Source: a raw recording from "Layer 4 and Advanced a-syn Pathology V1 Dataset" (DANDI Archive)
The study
Alpha-synuclein preformed fibrils, which seed Lewy-like aggregates, were injected into mouse primary visual cortex (V1). Neuronal calcium was then imaged in vivo, in layer 4 at 3-6 months after injection and in another mouse line at an advanced stage.

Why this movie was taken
It is one of many runs, spontaneous or with visual stimulation, collected to follow V1 activity. This is a run labelled DG (read as drifting gratings) in live Scnn1a-Cre:GCaMP8s mouse 1157, 6 months after injection; whether it received fibrils or was a control is not stated. Two-photon imaging shows GCaMP8s, mainly in layer 4 excitatory neurons; it brightens when they fire and does not label aggregates. Left: fluorescence, fixed contrast. Right: same field as dF/F over each pixel's 30th percentile in this clip, 0% (black) to +94% (white); fine speckle is noise, embossed edges are tissue motion. The clip covers 59.6 s of a longer run (raw frames 77-676 of 1500, 10 Hz); each of 150 frames averages four (0.4 s), so brief events are blurred. Frames were rigidly aligned and smoothed; bleaching was not corrected. Stimulus times are not stored; scale is not recorded; orientation may be rotated or mirrored.

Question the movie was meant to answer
Which labelled cells, if any, change in brightness during the run, when, and are changes shared or separate?

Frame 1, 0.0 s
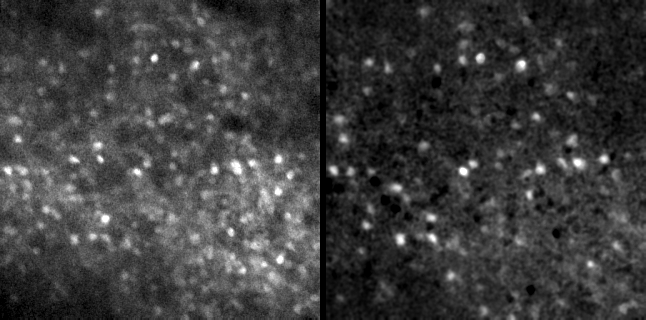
The system is a sheet of mostly layer 4 excitatory neurons in the visual cortex of a live mouse. These cells receive visual drive from the thalamus, reshape it through recurrent excitation and local inhibition, and pass it largely to layer 2/3. When one fires, calcium enters through voltage-gated channels and binds GCaMP8s, so a bright soma reports recent spiking. Neurons in mouse V1 typically prefer particular grating orientations and directions, so drifting gratings should recruit different subsets in turn. The study asks whether seeded alpha-synuclein pathology alters such activity, but this animal's treatment is unstated and aggregates are not labelled.

At this moment activity is sparse and distributed. A few dozen somata stand above their own baselines, some strongly, scattered among many labelled neighbours that remain near theirs. Some somata with strong raw fluorescence show little dF/F, so their brightness probably reflects indicator level or steady calcium rather than a current burst. A few soma-sized spots lie below their 30th percentile, which suggests cells that are more active at other times, although tissue motion could contribute. The diffuse glow between somata probably mixes neuropil and out-of-focus signal. One frame cannot tell whether the active cells began together or whether a grating is driving them.

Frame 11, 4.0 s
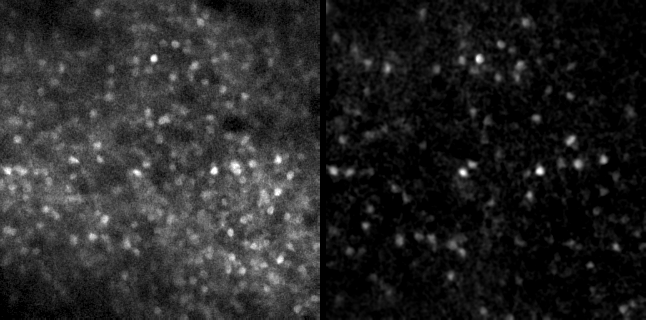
The layer 4 population shows two kinds of change: separate firing changes in individual neurons and, at the end, an abrupt fall shared across the field. One upper neuron that began among the strongest fades over the interval, as expected when spiking slows and calcium is cleared. At the right, one neuron stays steadily active until 3.6 s and weakens only with the shared fall. A nearby neuron dips around 2 s and recovers to stand out at 4.0 s. These different time courses argue against a single common burst.

Between 3.2 and 4.0 s, fluorescence drops by about 18% across the field. Active somata, resting somata, neuropil and the dim tissue around vessels all lose nearly the same fraction. Less activity in dendrites and axons, perhaps as a visual or arousal-related input ended, could dim the neuropil, but so even a fall also fits a change in illumination or light collection. The cells stay in place and equally sharp, which gives little support for a shift of the imaged plane. The recovering neuron's persistence shows that the fall did not silence every cell. Somata previously below baseline now merge into the dark background, so their disappearance does not show recovery.

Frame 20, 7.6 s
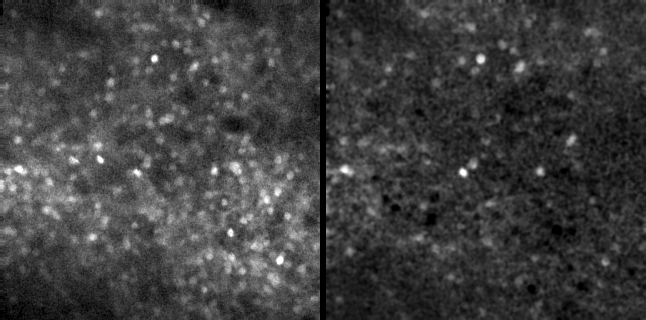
The layer 4 network changes on two levels again: a diffuse signal shared by the field rises and falls, while individual neurons follow their own courses. The diffuse signal recovers by 4.8 s, sinks by 6.4 s, most deeply at the lower right, then returns by 7.2-7.6 s. This recurrence makes my earlier idea of one input ending less likely. Waxing and waning population drive could produce it, but so could repeated axial motion or unstable illumination.

Against this, one central neuron stays strongly active throughout, suggesting sustained firing, while its neighbour to the right declines. A small cluster at the top peaks near 5.2 s and fades by 6.4 s, several lower somata active at 4.0 s quieten, and a left-edge neuron strengthens by 7.6 s. Such turnover fits changing stimulus preference or spontaneous activity. Some below-baseline somata reappear at 4.8 and 7.2 s in similar places, as expected if they had only been hidden by the dark background.

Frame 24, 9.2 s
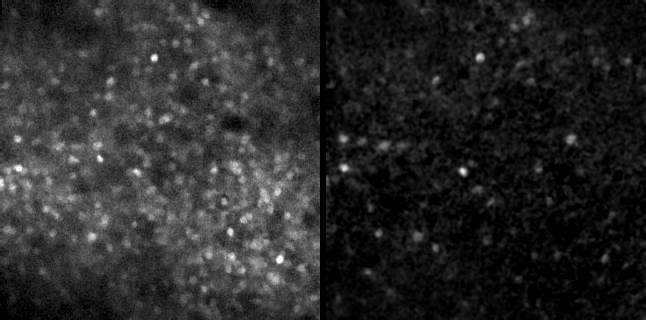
The layer 4 network's shared signal falls for a third time, while a few neurons keep firing through the drop. The diffuse signal stays high through 8.4 s, falls by 8.8 s and is still sinking at 9.2 s. Earlier lows came near 4.0-4.4 and 6.4 s. Repeated visual drive or slow arousal-linked fluctuation could produce this, but so few lows cannot establish a rhythm. Tissue shear at the lower right at 8.4 s comes just before the fall, yet the cells stay in place and sharp as the signal drops, so sideways brain movement explains little of it; axial movement remains possible.

The central neuron and one at the left edge remain well above baseline, probably through continued or repeated spiking. A second left-edge neuron strengthens by 8.4 s and persists, and a right-hand neuron stands out at 9.2 s. Meanwhile, the central neuron's upper-right neighbour and another cell farther right fade, and a few lower-left somata become distinct. Membership of the active group is therefore changing beneath the shared decline, as partly independent inputs would produce.

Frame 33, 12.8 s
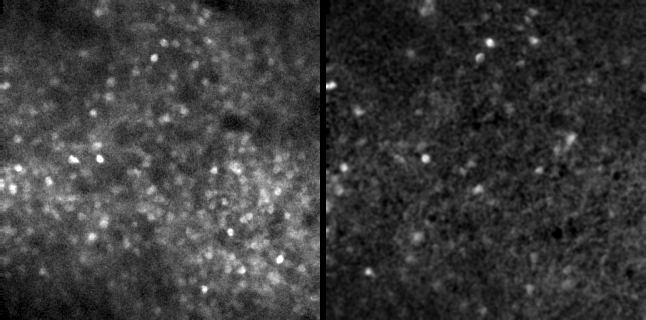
The layer 4 population replaces several of its active neurons while the shared signal recovers from a long trough. The trough lasts from 9.6 to 10.8 s, where it is deepest, and darkens the right side most. The signal then partly returns by 11.2-12.0 s and spreads across the field at 12.8 s. Lows so far, near 4.4, 6.4 and 10.8 s, are unevenly spaced, so no clear rhythm is evident yet.

The central neuron fades, as does the upper of the left-edge pair, while another cell higher on that edge appears at 10.4 s and remains active. A cell right of centre peaks near 11.2-11.6 s, then weakens. One upper neuron fades as its upper-right neighbour rises to a maximum by 11.6-12.0 s. This staggered recruitment during low diffuse signal fits separate inputs or grating preferences.

At 12.8 s, one strongly fluorescent lower-right soma falls below baseline against the rising background. It may be firing less, but a focal shift could also move it out of plane.

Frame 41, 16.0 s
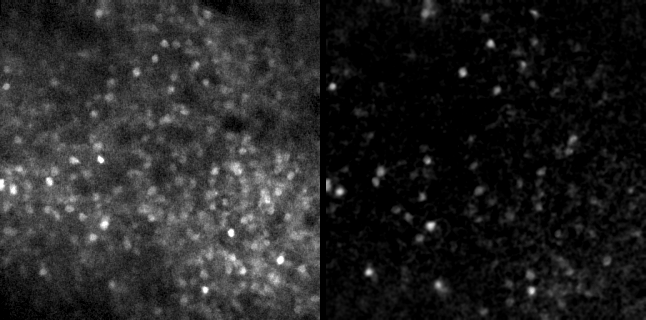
The layer 4 network recruits another set of neurons while the shared diffuse signal falls twice, to a low at 14.0 s and a much deeper one at 16.0 s. Between them it recovers mainly at the lower right, strongest near 14.4-15.2 s, so the fluctuation is not uniform across the field. Regional input could cause this, but so could tilt or axial motion.

Two upper neurons become active together by 14.0 s; one has weakened by 16.0 s while the other persists. Two cells lower down rise by 14.0-14.8 s and keep firing through the final fall, whereas the central neuron, so active earlier, stays at its baseline. These different durations favour separate inputs over a single population burst.

The lower-right soma that was below baseline is no longer so by 14.4 s, as renewed firing would produce. However, at 15.6 s it has an embossed rim and several neighbours sharpen together, so a shift in the imaged plane remains plausible.

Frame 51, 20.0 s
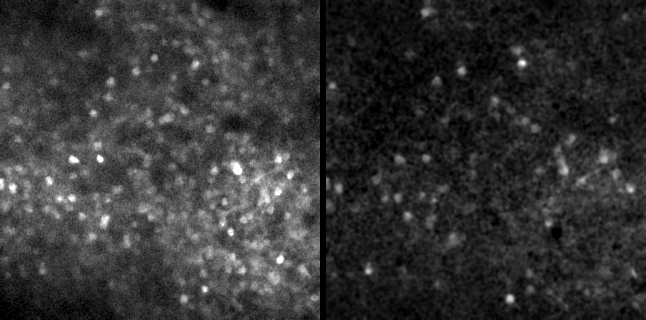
The layer 4 network turns over its active neurons while the diffuse signal partly recovers by 17.2 s, falls again at 18.0 s and rises through 20.0 s, most strongly at the right. Two neurons active at 16.0 s, one near the top and one low in the field, fade by 17.2 s. A left-edge pair is strongest near 17.2-18.0 s and then declines. An upper-right neuron and one near the bottom build up by 18.8-19.2 s and persist, so these recruitments span the shared low instead of following it.

At 20.0 s, a group of right-hand neurons stands out, and a thin straight process, probably a dendrite, becomes visible among them. Calcium entry during activity could reveal it, but so could a focal shift. A lower-right soma, probably the one below baseline at 12.8 s, again falls below baseline from 18.8 s and dims in raw fluorescence as its upper-left neighbour brightens. The cells around this pair keep their places and sharpness, so opposite changes in firing are a simpler reading than a shift of the whole plane, although a small local tilt cannot be excluded.

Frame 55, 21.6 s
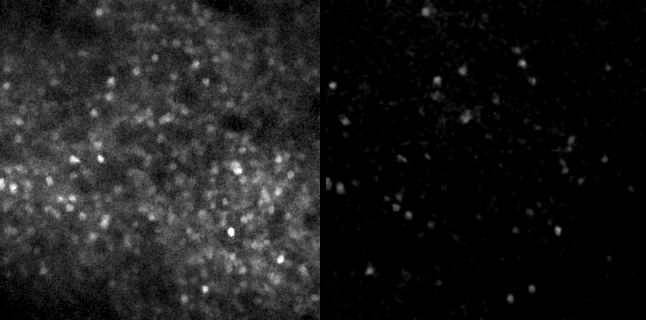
The layer 4 network loses its right-hand active group as the shared diffuse signal drops, from 20.4 s, first at the lower right, and then across the whole field by 21.6 s. Three neurons in that group peak together near 20.4 s and weaken afterwards, as a brief shared input followed by calcium clearance would produce. The thin process fades by 20.8 s, while a compact soma at its inner end brightens at 20.4 s. It could be that cell's dendrite, but the rapid change of shape also fits a moving focal plane.

The lower-right soma reverses from below baseline at 20.4 s to clearly above it by 21.2-21.6 s as its upper-left neighbour fades. The two change in mirror image while the other cells around them hold their positions and sharpness. That makes a wide focal shift unlikely and leaves opposite firing changes, perhaps opposite stimulus preferences, as the better explanation; a very local displacement is still possible.

Elsewhere, an upper-central neuron emerges from 20.8 s and a left-edge neuron by 21.6 s, both against the falling background, so recruitment of individual cells probably continues.

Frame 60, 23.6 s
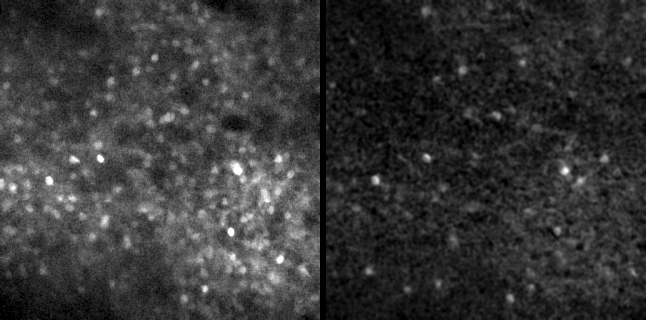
The layer 4 network passes through a deeper shared low and then recruits a new set of neurons as the diffuse signal returns. The low reaches its floor at 22.0-22.4 s. Many upper, left-edge and lower-field neurons active at its start fade meanwhile, probably as spiking slows and calcium clears. One upper-central neuron instead brightens by 22.4-22.8 s, before the field recovers, then weakens, so its activity is not simply following the shared signal.

Recovery begins in patches at 22.8 s and covers the field by 23.2-23.6 s. Two adjacent right-hand neurons emerge together at 23.2 s; the upper one strengthens further by 23.6 s, as two left-of-centre neurons also build up. Each rises well above the returning glow, which favours firing, perhaps from a common visual or arousal-linked input, though focal drift could still contribute.

The lower-right soma fades by 22.4 s and has a dark rim at 23.6 s, so movement still clouds its signal.

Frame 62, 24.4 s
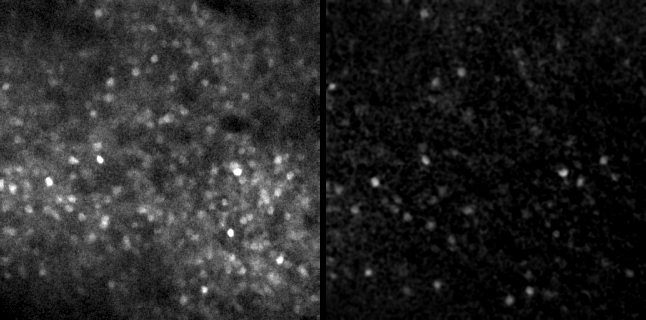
The layer 4 network's shared signal collapses again less than a second after it recovered. It eases slightly by 24.0 s and drops sharply by 24.4 s, most deeply at the right and lower right. Falling neuropil input could do this within one 0.4 s frame, since GCaMP8s decays quickly, but so could a tilt of the imaged plane.

The right-hand neurons peak in sequence. The upper one of the adjacent pair is already weakening at 24.0 s, when its lower neighbour and a third cell to the upper right are strongest. All three then dim but remain active, so they probably share some drive without firing in lockstep. The two left-of-centre neurons persist through the fall, while an upper-central pair fades by 24.0 s.

A left-edge neuron and one near the bottom strengthen by 24.4 s. Several faint lower-left somata also become distinct, probably newly active, although focal drift could have brought them into plane.

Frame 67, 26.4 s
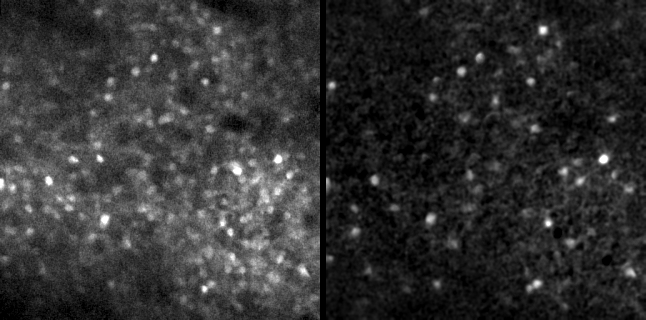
The layer 4 network stays in its shared low through 25.2 s, then the diffuse signal returns unevenly. It rises on the right and upper field at 25.6 s, still lags at the left at 26.0 s and covers the field by 26.4 s. Regional input could spread this way, but so could tilt of the imaged plane.

An upper neuron rises during the low, peaks at 25.2-25.6 s and then weakens, so its firing probably does not depend on the shared recovery. A neuron near the top appears faintly at 25.6 s and is strong by 26.0 s. The third right-hand cell, nearly quiet at 25.2 s, becomes the most active of its group, a probable second bout of spiking that its neighbours match only weakly.

The lower-right soma drops below baseline from 25.6 s as its upper-left neighbour brightens more strongly than before, repeating their exchange. A second soma farther lower right also falls below baseline by 26.4 s. The rest of the local cells stay as sharp as they were, so lower firing in these somata is at least as likely as a focal shift.

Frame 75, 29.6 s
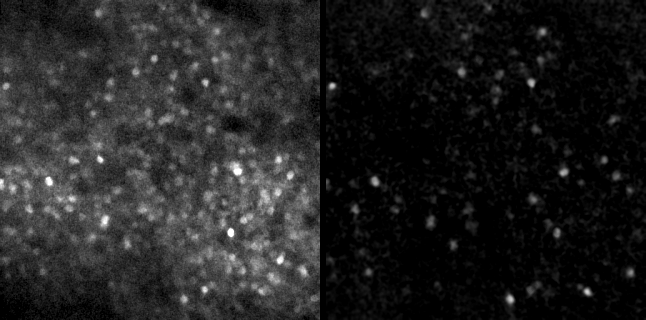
The layer 4 network passes its activity among neighbouring neurons, then loses most of its shared signal. The diffuse signal eases by 27.6 s, rises on the right at 28.0-28.4 s and falls steeply through 29.6 s. The third right-hand cell declines from 27.6 s as the upper cell of the adjacent pair builds to a peak at 28.0-28.4 s, so their probable bursts overlap without coinciding. A lower-left neuron follows a similar course. Two neurons near the bottom emerge by 27.6 s and outlast the collapse, as continued firing would produce.

The lower-right soma stays below baseline through 28.8 s, then jumps above it within about 0.8 s, by 29.6 s, as its upper-left neighbour falls. Its reversal again coincides with a shared fall, as at 21.6 s, so the same cause could act on both. The surrounding cells do not blur, shift or change their arrangement across the switch, which favours a rapid change in firing of this pair over movement of the plane. The second soma recovers earlier, by 27.6 s, so it follows its own course.

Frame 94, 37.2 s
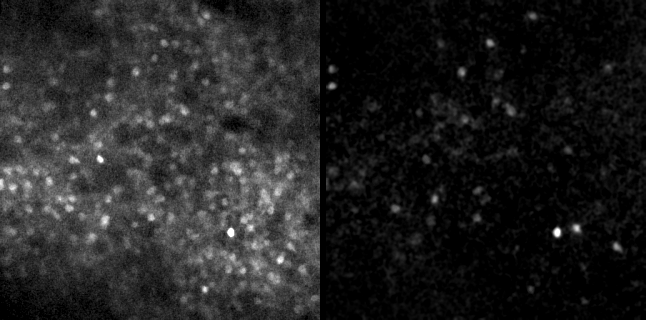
The layer 4 network swaps small active sets through repeated shared falls. The diffuse signal recovers at 31.2 s and again at 32.8-33.2 s, collapses to its deepest low so far at 34.0-34.4 s, returns weakly, dips at 36.0 s and partly returns by 37.2 s.

Some neurons now pulse in turn. One below and left of centre peaks at 32.0 and 36.0 s, while two upper-central cells peak together at 33.2 and 37.2 s. Spacing of about 4 s with different phases would fit a repeating visual stimulus driving different cells at different points of its cycle, but two pulses each cannot prove it.

A left-side neuron active at 29.6 s fades by 33.6 s, and the right-hand and bottom neurons largely quieten. Two neighbouring pairs turn on one after the other, an upper-left pair by 32.0 s and a lower-left pair by 33.2-33.6 s, each waning from 34.8 s. Shared input or recurrent coupling could do this. A top neuron builds from 34.8 s and persists.

The strongly fluorescent lower-right soma, probably the one followed earlier, becomes very active by 32.0 s and stays so through 37.2 s, joined from 33.6 s by a neighbour to its right. Because it no longer falls when the shared signal returns, sustained firing becomes more plausible, although a lasting focal offset remains possible.

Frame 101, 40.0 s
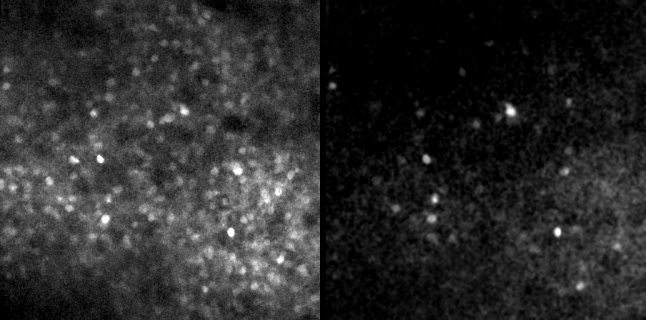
The layer 4 network builds a new active set during a shared low, before the diffuse signal returns to part of the field. That signal drops sharply by 37.6 s, flickers back weakly at 38.4 s, then rises from the lower right at 39.6-40.0 s while the upper-left field stays dark. Regionally biased input could produce this gradient, but so could tilt of the imaged plane.

An upper-central neuron, one left of centre and one below it strengthen together through 38.4-39.2 s and remain active. Their rise precedes the regional recovery, so they probably share a drive that is not simply the diffuse signal. The lowest of the three reaches another peak at 39.6 s, after those at 32.0 and 36.0 s, so its pulses keep a spacing near 4 s, as repeated visual drive would produce. Two top neurons fade over the same period. By 40.0 s, a lower-left neighbour, a right-hand cell and one near the bottom have joined.

The lower-right soma stays strongly active through both the fall and the rise while its right neighbour steadily fades, further favouring sustained firing in this bout.

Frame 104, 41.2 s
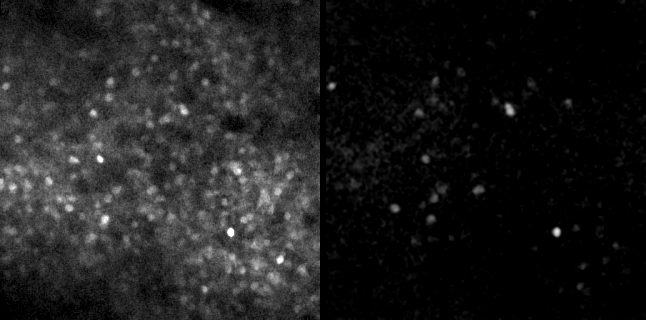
The layer 4 network loses its shared signal again, and the regional bias reverses as it falls. The diffuse signal, strongest at the lower right at 40.0 s, spreads into the upper left by 40.4 s, drops across the field by 40.8 s and by 41.2 s lingers only faintly at the left. Drive shifting across the cortex could produce this reversal, but so could a rocking image plane. Embossed streaks at the right at 40.4 s show tissue movement just before the fall, as at 8.4 s, but the cells stay in place and equally sharp through the drop, so sideways movement can explain little of it.

The right-hand and bottom neurons fade with the regional signal. The left-of-centre neuron and the one below it also weaken, probably as spiking slows. In contrast, a central neuron emerges clearly by 40.8 s and persists, the lower-left neighbour strengthens, and a few upper-left somata become distinct by 41.2 s. The lower-right soma remains the most active through this fall too, consistent with sustained firing.

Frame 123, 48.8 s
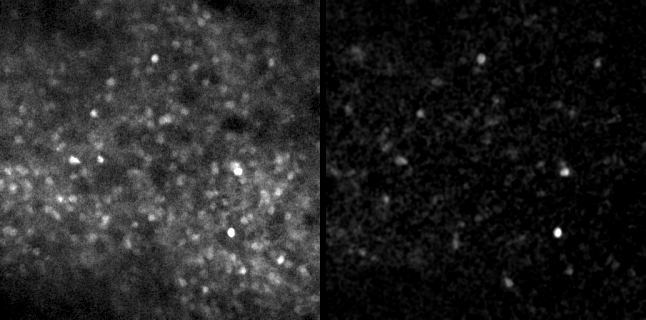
The layer 4 network replaces most of its active neurons across several deep shared lows, while the lower-right soma stays active throughout. The diffuse signal bottoms at 41.6 s, its deepest point so far, returns mainly at the lower right by 42.4 s, falls again at 43.2-43.6 s, reaches another deep low at 46.0-46.4 s and covers the field by 47.6 s.

The upper-central neuron stays strong through 42.4 s and fades by 44.8 s. The left-of-centre neuron revives and another left-side cell joins it by 42.4 s; both decline afterwards, as an upper-left neuron strengthens. A small cluster near the bottom lights up at 45.6 s and remains active through the 46.4 s low, which favours local firing. A top neuron and a right-hand neuron then stand out by 47.6 s with the returning glow. The right-hand cell weakens by 48.8 s while the top one persists, so any common drive does not set their durations.

An upper-central cell that pulsed at 33.2 and 37.2 s does so again at 41.2 and 45.6 s, keeping a cycle of about 4 s beneath this turnover. The lower-right soma dims slightly at 42.4 s but remains intense through both the 46.4 s low and the 47.6 s recovery. That independence further supports prolonged spiking, although a lasting focal offset could still contribute.

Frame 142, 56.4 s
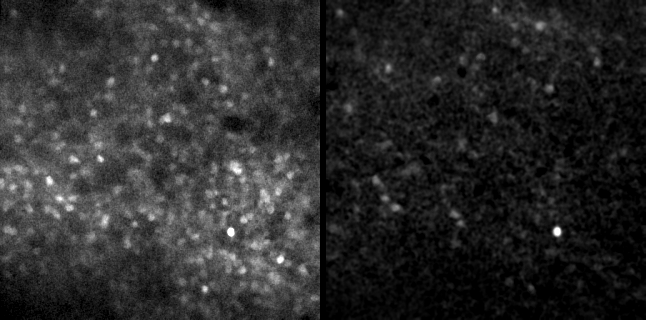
The layer 4 network swaps active neurons through two deep shared lows, at 50.0 and 54.8 s, with recoveries at 51.2 s, briefly and partly at 53.2 s, and by 56.4 s. The two deep lows follow that of 46.4 s at roughly 4 s intervals. The upper-central pulsing cell, quiet in between, peaks at 49.6 and 53.2 s, so the same cycle appears in single neurons and in the shared signal, as periodic visual drive would produce.

An upper-left neuron peaks during the first low and is nearly quiet by 52.8 s, when another above it stands out before fading by 55.2 s. The right-hand neuron also quietens by 52.8 s and the top one weakens. By 56.4 s, a short row of left-side somata and several upper cells become active, so turnover continues across both shared states.

The lower-right soma dims at 50.0 s and stays dimmer as the glow returns at 50.8-51.2 s, then regains its intensity by 52.0 s and holds it. Its activity is probably a long bout with a partial lull, though focal movement could also produce the dip. At 56.4 s, two upper soma-sized spots lie below baseline, from reduced firing or a shifted plane.

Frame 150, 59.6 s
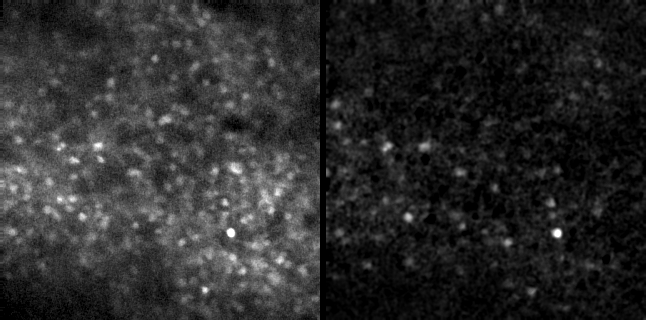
The layer 4 network hands activity to a left and central group as the diffuse signal strengthens there by 58.0-58.4 s, then falls by 59.2 s. The left-side row and most upper cells fade. A left-side neuron builds from 57.6 s, two central cells emerge by 58.0 s, and a lower-left neuron peaks at 59.2 s, then weakens. Their staggered rises, some outlasting the glow, fit partly separate drives.

Focal movement may contribute on this side too. One soma drops below baseline from 57.6 s while the neuron just above it brightens by 59.2 s, and the row's uppermost cell goes from active to below baseline by 58.0 s.

The lower-right soma stays intense to the end, favouring prolonged firing. Across the clip, neurons change mostly at separate times, but not at random. About one in six of the 165 measured somata pulses with a 4.0 s period, in at least two groups about half a cycle apart, and almost none does at neighbouring periods. The same 4.0 s period appears in three other grating runs, one from this mouse, and not clearly in two spontaneous runs, so it probably reflects the repeating stimulus. Without stimulus times, the preferred grating of each cell still cannot be identified, and nothing here reveals synuclein pathology.

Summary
Mouse V1 layer 4 excitatory neurons receive thalamic visual input, shape it through recurrent excitation and inhibition, and pass much of it to layer 2/3. Spiking admits calcium, which brightens GCaMP8s.

A small, changing set of neurons was active over 59.6 s. A scattered group at 0.0 s was largely replaced by 12.8 s. Right-hand neurons brightened together at 20.4 s, then neighbours peaked in sequence around 23.6-24.0 s. Local pairs followed at 32.0 and 33.6 s, central and left-of-centre cells around 38.4-40.0 s, and a left-central group at 58.0-59.2 s. Individual episodes ranged from under a second to many seconds.

Beneath this turnover ran a cycle of 4.0 s. About one in six measured somata (28 of 165) pulsed with it, in at least two groups roughly half a cycle apart; one upper-central cell peaked at 33.2, 37.2, 41.2, 45.6, 49.6, 53.2 and 57.2 s. The diffuse signal, probably neuropil plus out-of-focus light, carried the same period less cleanly, with its deepest lows near 34.4, 37.6, 41.6, 46.4, 50.0 and 54.8 s. Resting somata and vessel regions dimmed with it, often nearly in proportion, so part of it may be a change in light level. Cells stayed in place and sharp, so movement explains little. One lower-right soma, often below baseline earlier, was strongly active from about 31 s to the end, apart from partial dips.

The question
The movie answers this partly. Dozens of somata brighten and fade, mostly at separate times. The frames at 0.0, 12.8, 24.4, 40.0 and 59.6 s show largely different active sets, with at most three cells shared between any two. Some changes are shared: the right-hand group at 20.4 s, the pairs at 32.0 and 33.6 s, and the somata that follow the 4.0 s cycle. That period also appears in three other grating runs, including one from this mouse, but not clearly in two spontaneous runs, so it is probably stimulus-driven. Frame averaging hides brief events, and mean fluorescence fell by about 11% from the first to the last 10 s, which makes early activity look stronger. Without stimulus times or treatment identity, the movie cannot show grating tuning or an effect of alpha-synuclein.

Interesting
1. The lower-right soma shifts from below baseline (0.0, 12.8 s) to prolonged high fluorescence (32.0-59.6 s), after swapping brightness with an upper-left neighbour at 20-21.6 and 26-29.6 s. This could be sustained firing, impaired calcium clearance or a lasting focal offset. The change is certain; firing is the likeliest, because surrounding cells did not change plane visibly during the swaps. In another fibril-seeded cortex, activity rose without a change in calcium-transient kinetics [PMC8643497], but this mouse's treatment is unknown. Test with a calcium-independent red marker, multi-plane imaging and targeted recording.

2. The 4.0 s cycle recruits cells at different phases. Grating onset and the interval between gratings could drive the two groups. I am confident in the period, moderately confident that the stimulus sets it, and unsure of the phases' meaning. Uneven spread of the diffuse signal (39.6-41.2 s) could be regional visual drive or tilt. Test against stimulus, pupil and locomotion records, with axial-motion correction.

3. Neighbouring neurons sometimes activate together or in sequence (24.0, 32.0, 33.6 s). Shared thalamic input or recurrent coupling is possible, but over the whole clip nearby cells were no more correlated than distant ones, so chance is a serious alternative and my confidence is low. Test whether nearby pairs exceed shuffled controls across all runs after motion and neuropil correction, then probe connections with holographic stimulation.

